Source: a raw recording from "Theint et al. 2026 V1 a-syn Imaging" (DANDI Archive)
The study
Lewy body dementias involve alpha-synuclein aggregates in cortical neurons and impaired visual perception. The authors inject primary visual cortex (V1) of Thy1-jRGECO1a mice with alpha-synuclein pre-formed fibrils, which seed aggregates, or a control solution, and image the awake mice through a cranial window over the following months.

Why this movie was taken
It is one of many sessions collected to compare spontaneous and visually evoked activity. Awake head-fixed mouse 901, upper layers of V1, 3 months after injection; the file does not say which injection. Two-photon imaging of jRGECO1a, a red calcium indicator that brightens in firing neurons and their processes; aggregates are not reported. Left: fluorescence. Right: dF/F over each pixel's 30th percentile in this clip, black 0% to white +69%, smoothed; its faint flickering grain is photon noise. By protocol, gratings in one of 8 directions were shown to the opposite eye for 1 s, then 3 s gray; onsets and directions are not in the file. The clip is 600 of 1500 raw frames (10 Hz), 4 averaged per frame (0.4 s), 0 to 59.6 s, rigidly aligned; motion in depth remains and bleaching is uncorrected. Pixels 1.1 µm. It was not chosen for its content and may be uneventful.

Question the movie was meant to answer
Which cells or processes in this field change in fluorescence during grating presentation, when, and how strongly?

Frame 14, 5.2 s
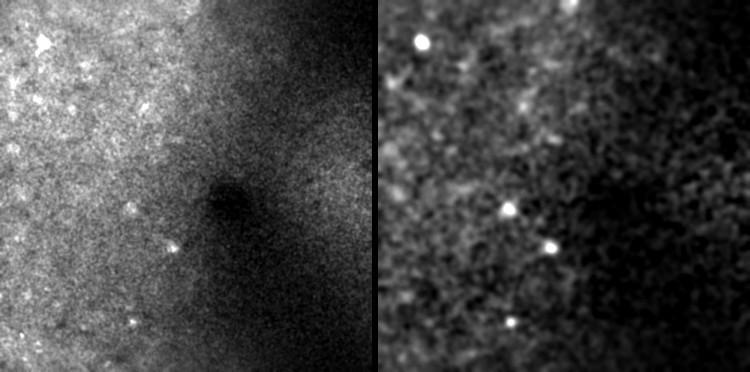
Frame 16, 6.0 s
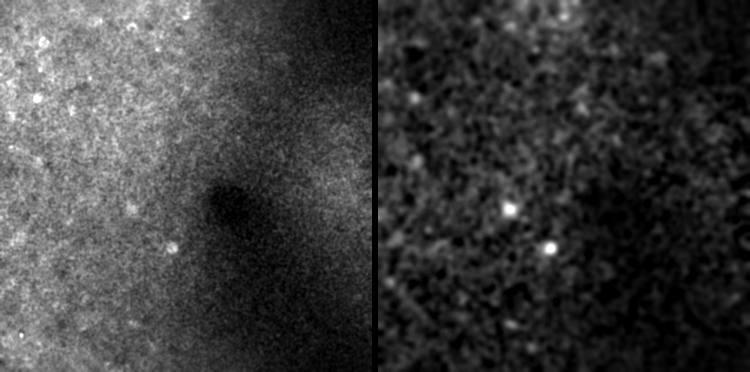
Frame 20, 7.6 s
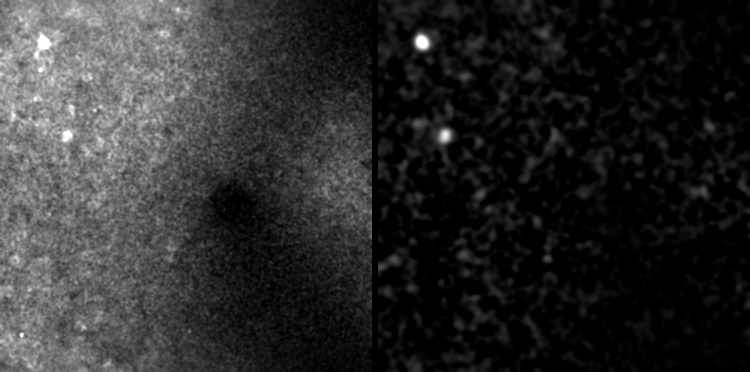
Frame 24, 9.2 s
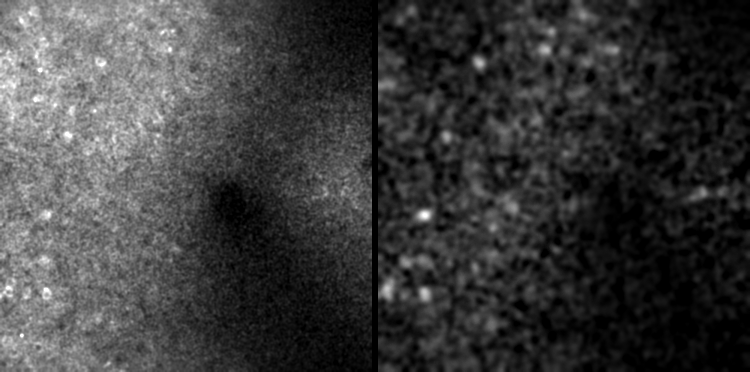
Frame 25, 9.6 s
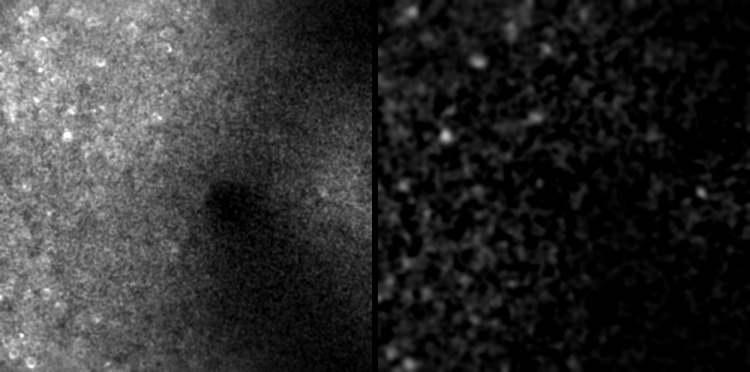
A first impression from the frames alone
Ring-like neuron rises near some light pulses, with a possible spacing of about every third one. The notes list rises at 3.2, 14.4, 17.2, 18.4, 27.2 and 39.6 s. A weak ring with a small dF/F spot also seems to appear in the same place at 50.8 s, just after the 50.4 s pulse. Leaving out 17.2 and 18.4 s, the events fall about 11-13 s apart, close to three stimulus cycles. In V1 a direction-tuned cell would respond to only some trials, so partial locking is what tuning predicts. Against it, the cell is already raised at 14.0 s, before the 14.4 s pulse, and 17.2 s is out of phase. The cell was picked after looking and its sparse responses could be chance.

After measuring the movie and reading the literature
One neuron's flashes are not clearly stimulus-locked
A single mouse visual-cortex neuron truly brightens about eight times in a minute, and seven of fifteen four-second light pulses (probably the visual stimulus) are followed by such a flash, but neither that timing nor the 'every third pulse' spacing beats what chance gives when all the neurons in the field are tested.

The tests that would establish grating locking either failed or could not be run. True onsets, directions, native 10-Hz frames and the other 900 raw frames were not available. Those that could be run came out against the idea once the number of cells was counted.

The firing itself is real. Read against surrounding tissue, the ring-shaped neuron shows transients of 25-71% dF/F at 3.2, 14.4, 17.2, 18.4, 27.2, 39.6 and 50.8 s, and a weaker one at 59.2 s. At all seven listed times it exceeds every one of 324 control disks in the same frame, and all seven persist in 12 of 12 extraction settings. The frames show a crisp ring, and motion and sharpness do not follow it.

The clock is real too. Dark parts of the field brighten every 4.0 s in 15 of 15 cycles, in three of three other grating movies, and in neither black-screen movie of this mouse. I infer screen light; whether it marks grating onset is not shown.

Seven of 15 pulses are followed within 1.2 s by a rise, and the cell's average cycle is highest there. Yet half-rise times run from -1.46 to +0.95 s around the pulse, wide for an indicator with a published half-decay of 110-180 ms. The roll test gives p=0.005, which is rank 4 of 102 cells and 0.51 after correction. Its lock score, 3.8, is matched in spontaneous movies given an arbitrary clock (up to 4.3), and rises if the clock is moved 0.4 s before the pulse. The same measure does find locked cells: 16 of 96 and 5 of 107 score at least 6 in two other grating movies, but 0 of 87 in the third and 0 of 102 here.

The every-third spacing is the strongest point in favour: 5 of 5 such pulses against 2 of 10 others, and p=0.00075, lowest of 102 cells. But correction for cells brings it to about 0.08, and allowing spacings of two to seven gives 0.026, with seven cells as low. Its p varies from 0.003 to 0.105 with the response window. Direction tuning does not predict it: in a fixed order of eight directions every third trial differs, and in blocks of eight one direction cannot fill five of 15 trials (inference).

A short excerpt and a hand-picked cell suffice to explain the pattern. The nearest paper I opened already describes responses on only some trials and tuning misread from few events. Nothing new is left. The source paper's text was not accessible.

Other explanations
1. Weakly or partly grating-driven cell, tuned or not, at low reliability (about 28%). For: phase preference near the pulse, 7 of 15 trials; locked cells in another mouse are also raised a frame before the pulse maximum, so early onsets do not exclude it. Against: the corrected tests above; onset scatter of 1.5 s even without 17.2 s. Direction tuning does not predict every third trial: in a fixed repeating order of 8, pulses 0, 3, 6, 9, 12 are five directions; in blocks of 8 with each once, one direction cannot fill five of 15 trials (inference, order unknown). Lag-8 trial correlation is -0.40.

2. A true 12-s rhythm (about 4%). For: mod-3 p=0.00075, lowest of 102 cells; no cell below 0.002 in spontaneous movies at 10 offsets; lag-3 r=0.75; autocorrelation 0.28 at 12.0 s. Against: about 0.08 after 102 cells; 0.026 for this cell when spacings 2-7 are allowed, with 7 of 102 scoring as low; 23.6 s is a stronger lag; p runs 0.003-0.105 with the response window.

3. Stray light, motion or focus (under 3%): against are annulus subtraction, 324 control disks and shift/sharpness correlations.

Could processing have made it? Four-frame averaging blurs onset order below 0.4 s and may make the 14.0 and 18.0 s rises look early; baseline choice does not create the rises, which are in the raw left panel. The 15-cycle excerpt, and picking one cell, can produce the apparent every-third spacing by chance.

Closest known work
PMC8114876 (opened), nearest: many mouse visual-cortex neurons show large fluorescence changes on only some trials, and tuning read from a few noisy events misleads. Same problem; differs in indicator (Allen dataset), known stimuli and 15 repeats.

PMC6181368 (opened): Thy1-jRGECO1a, V1 layer 2/3, gratings in eight directions; tuned subsets, 52% responsive cells, half-decay 110-180 ms, compatible with one-frame events here. Differs: lightly anaesthetised, known stimulus times, no fibrils.

PMC7092962 (opened): only about half of superficial layer 2/3 V1 neurons respond to gratings. Same weak superficial drive; different preparation.

PMC8643497 (abstract opening only): cortical circuit dysfunction after alpha-synuclein seeding; does not address this point.

Left as new: nothing beyond one more example of a sparse, unreliable cell.

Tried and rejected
- Light leak as source of the rises: rejected.
- Motion or focus: rejected.
- Early onset at 14.0 s as decisive against locking: softened, because dark pixels are already 4.2 units up in that frame and locked cells elsewhere rise early. The 18.0 s onset has no such light.
- Every-third spacing: not significant across cells and spacings; at other clock offsets its p is 0.0013-0.80.
- First-version claim of a 'weak preference' as the leading reading: demoted after the spontaneous-movie control.
- Whole-field response: population cycle mean flat within 0.004 dF/F; event peaks are fewest at 0-0.8 s, opposite to this cell, not pursued.
- Any-spacing test reached 0.00025 in each spontaneous movie, once apiece, over 10 offsets, showing how easily it is beaten by searching.
- Not run, because the data are absent: alignment to true onsets and directions, native 10 Hz, full 1500 frames.

